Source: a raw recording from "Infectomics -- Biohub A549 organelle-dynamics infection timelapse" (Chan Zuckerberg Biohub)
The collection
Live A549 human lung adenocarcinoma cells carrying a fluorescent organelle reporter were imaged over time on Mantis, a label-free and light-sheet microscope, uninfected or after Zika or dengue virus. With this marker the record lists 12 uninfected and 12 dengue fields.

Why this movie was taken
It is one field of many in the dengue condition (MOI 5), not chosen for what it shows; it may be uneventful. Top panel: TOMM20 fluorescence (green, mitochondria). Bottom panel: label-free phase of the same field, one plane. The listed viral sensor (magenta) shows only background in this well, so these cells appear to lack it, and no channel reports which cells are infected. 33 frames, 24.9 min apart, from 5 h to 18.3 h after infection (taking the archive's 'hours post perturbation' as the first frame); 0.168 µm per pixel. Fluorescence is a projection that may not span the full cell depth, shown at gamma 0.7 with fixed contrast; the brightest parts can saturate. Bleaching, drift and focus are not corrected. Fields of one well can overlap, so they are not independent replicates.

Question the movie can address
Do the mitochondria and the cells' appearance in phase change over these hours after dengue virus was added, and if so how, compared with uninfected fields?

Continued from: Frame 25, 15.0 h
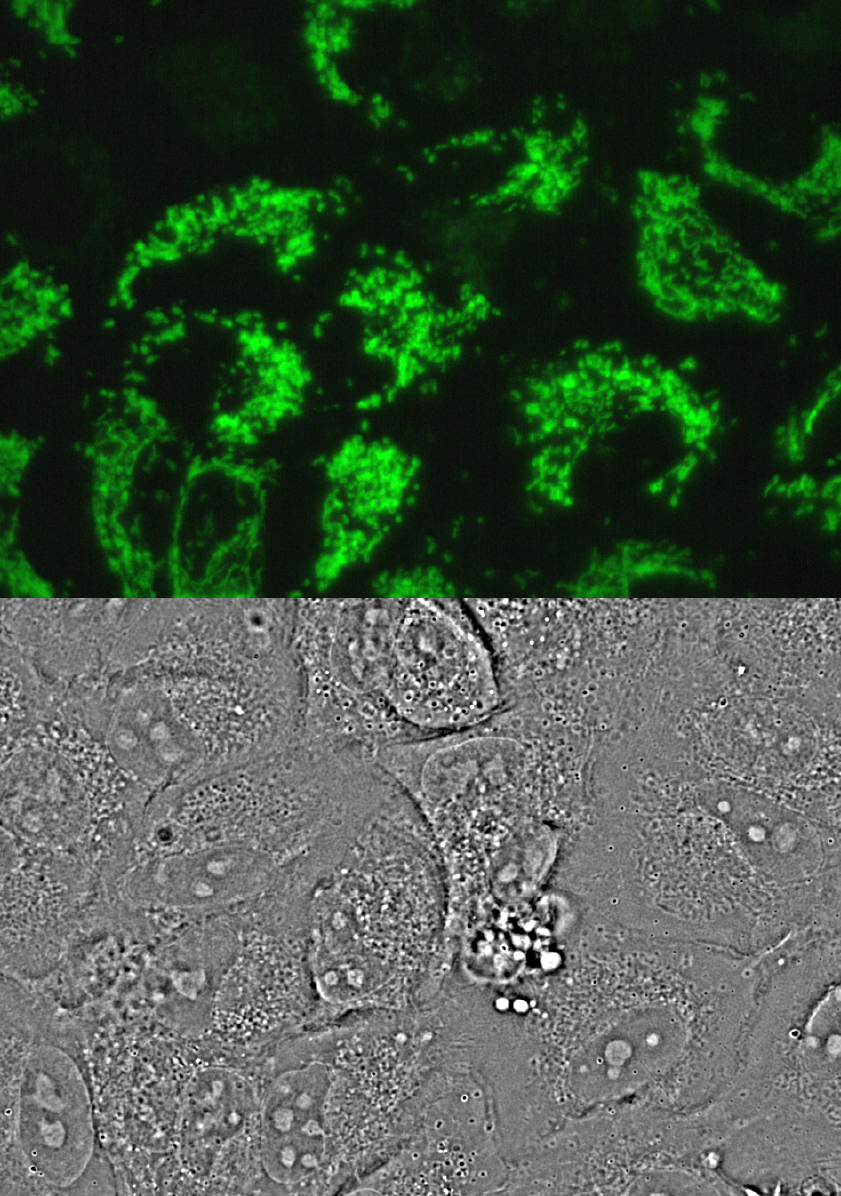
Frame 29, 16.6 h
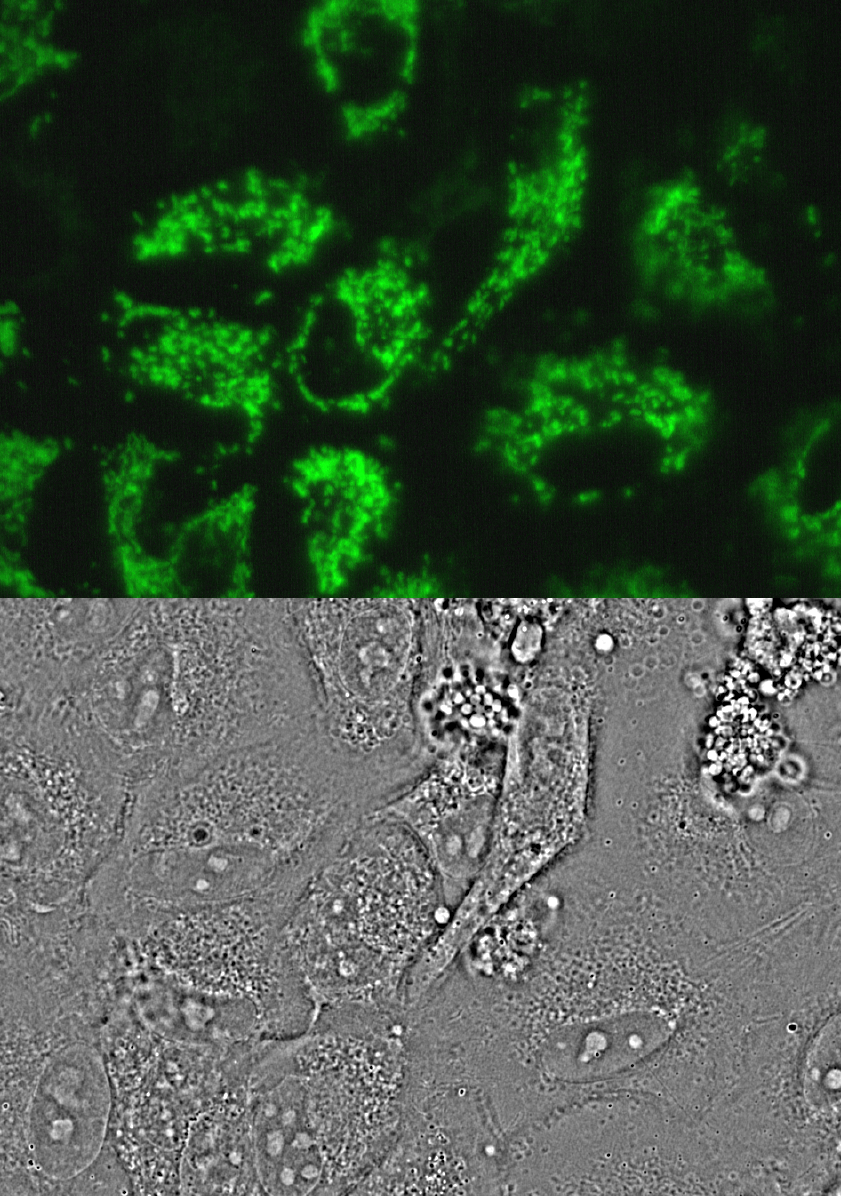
Cell death now extends to two more neighbours. The right-hand cell of the upper compact pair, with a clear nucleus at 15.0 h, is a blebbing cluster by 15.4 h and then shrinks, a speed that fits apoptosis. The upper-right cell follows by 15.8 h: its mitochondrial arc collapses to a dim patch beneath refractile bodies, as TOMM20 is lost or carried out of the imaged depth. By 16.2 h a second group of bodies lies at the edge above it, from its own fragments or another death. The compact cell's partner keeps its nucleus and a mitochondrial ring. Reporter overload is an unlikely shared cause, because the compact cell and the dead daughter carried very little TOMM20. No comparable breakdown was seen in three uninfected fields, so infection is plausible but unproven.

The second daughter survives: a faintly TOMM20-positive cell with a distinct nucleus lies beside the flattened neighbour from 15.8 h. That neighbour elongates into a spindle with a long tail, and its mitochondria line up along the axis, probably on microtubules. Left of it, the network closes around its nucleus by 16.6 h. The lower-left pair's filaments become less distinct, but focus softens too.

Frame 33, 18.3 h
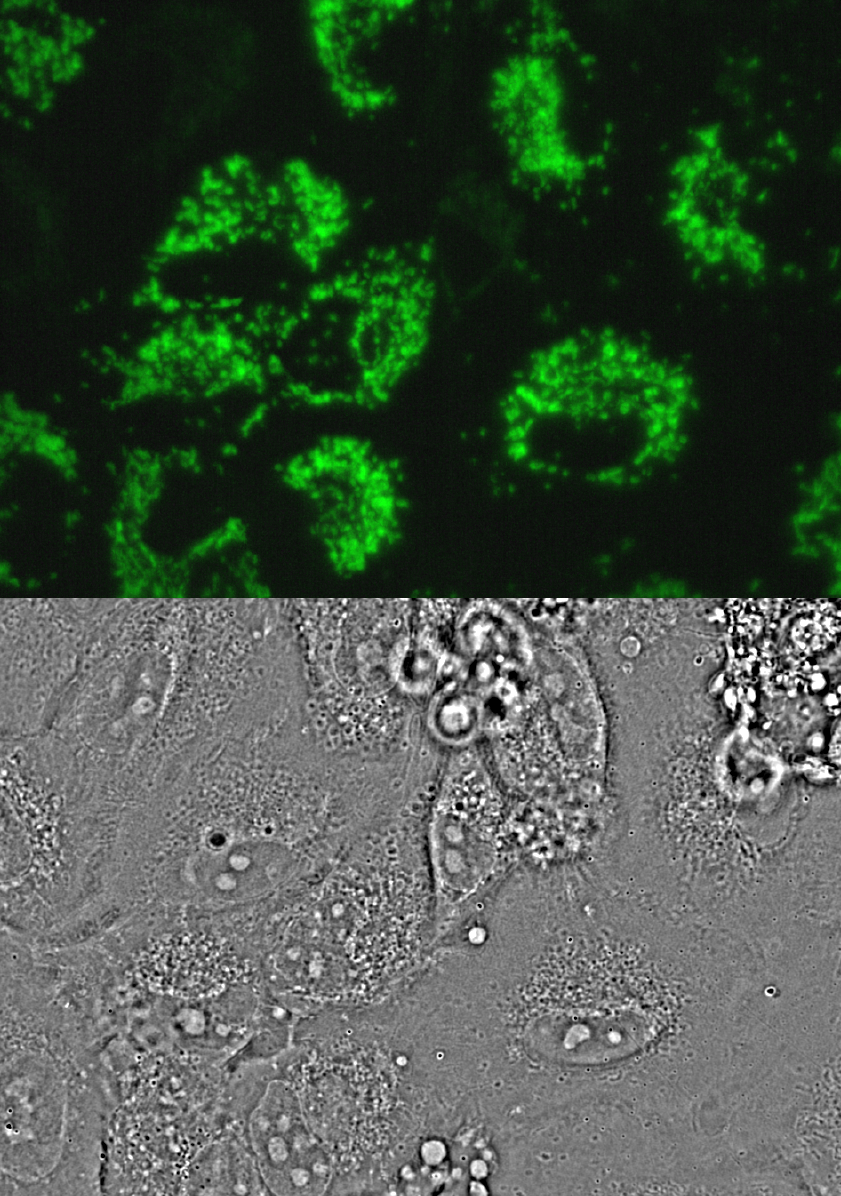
The spindle cell lets go of its rear attachment and pulls itself together: its tail is thinning by 17.5 h and gone by 17.9 h, and the mitochondria that lined it gather into a compact mass. Actomyosin contraction after adhesion loss probably drives this. The dead daughter's refractile bodies travel with the retracting end, so they probably stick to it; engulfment is possible but not shown. The surviving daughter keeps its nucleus and faint TOMM20 as it stretches into a narrow form.

The upper dying cell's remains change from fine granules into large, rounded bodies, consistent with swelling as membranes fail. Similar bodies appear at the lower edge by 18.3 h, from another death or arriving debris.

Surviving flat cells retain their networks. The lower-right ring, tubular when sharply focused at 17.1 h, nearly recloses but looks granular at 18.3 h; fission or softer focus could explain that. Without a uniform shift or infection marker, this field alone cannot attribute the deaths or remodelling to dengue.

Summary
These A549 cells maintain mitochondrial networks that motors, fusion, fission and cell shape continually remodel. From 5 to 10 h, TOMM20-marked tubules shift between perinuclear clusters, arcs and rings, while the compact upper cells spread and contract. A left-edge cell abruptly loses its nucleus and faint fluorescence between 7.5 and 7.9 h, probably by lysis. A granule-rich, weakly TOMM20-positive cell rounds up and divides at about 10.4 h, and its daughters have recognisable nuclei by 12.1 h. One daughter blebs at 12.9 h and fragments, probably by apoptosis; the other contracts, slides past its neighbour and survives. Two further cells, one in the upper compact pair and one at upper right, break down at 15.4 and 15.8 h; refractile remains persist at 18.3 h. A flattened neighbour stretches into a spindle by 16.6 h, then retracts its tail by 17.9 h, gathering its mitochondria. Surviving flat cells keep their networks, although many look more punctate by the end, while a lower-left pair shows long filaments around 14–15 h.

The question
Partly. Mitochondria and phase appearance both change, but only phase differs clearly from the uninfected fields compared. Here the median visible TOMM20 segment shortens from about 1.2–1.3 µm early to 1.0–1.2 µm late. In three uninfected fields it also shortens, from about 1.0–1.2 to 0.8–1.0 µm, with rods replacing tubules in many cells. Softer, dimmer late images contribute to both, so the punctate shift is not evidence of a dengue effect. Phase shows four cells breaking down at 7.9, 12.9, 15.4 and 15.8 h. A second field of this dengue well loses at least two, at about 14.1 and 15.8 h, while no comparable breakdown was seen in the three uninfected fields, where several cells divided. That association fits infection. However, the uninfected fields share one well and are partly sparser, fields of a well may overlap, and infected cells are unmarked. In other work, A549 cells at MOI 10 showed impaired mitochondrial intermixing at 24 h without significant cytotoxicity [PMC4696832], so deaths this early need not be direct viral killing. Attribution remains unproven.

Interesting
1. Nucleoli in several right-hand cells look fewer, rounder and sharper at 12.1–15.0 h than at 5.0–7.9 h. By eye, many uninfected nucleoli stay irregular, but some are round, and a second dengue field has round ones from the start. This could reflect nucleolar stress, cell-cycle stage or focus. Confidence is low. Score nucleoli in focus-matched fields, then stain fibrillarin and measure EU incorporation with dengue NS3.

2. At 18.3 h, phase granules crowd the same perinuclear territory as TOMM20 in the lower-right ring cell and a left-hand cell, leaving a smoother periphery. Organelles may be gathering together, perhaps with viral membranes, but uninfected cells also hold granules around their nuclei. Overlap is fairly clear; its cause is not. Co-image ER, lysosomes and dsRNA, and perturb dynein.

3. Filamentous and punctate networks coexist in neighbouring cells at 14–15 h: visible segments average about 4.5–6 µm in the lower-left pair and 3.3–4.4 µm in nearby cells at the same focus. Cells may differ in fission–fusion balance through infection, stress, reporter level or cell-cycle stage. I am moderately sure of the contrast, unsure why. Fix afterwards, stain NS3, phospho-Drp1 and cyclins, and match each cell to its movie history.

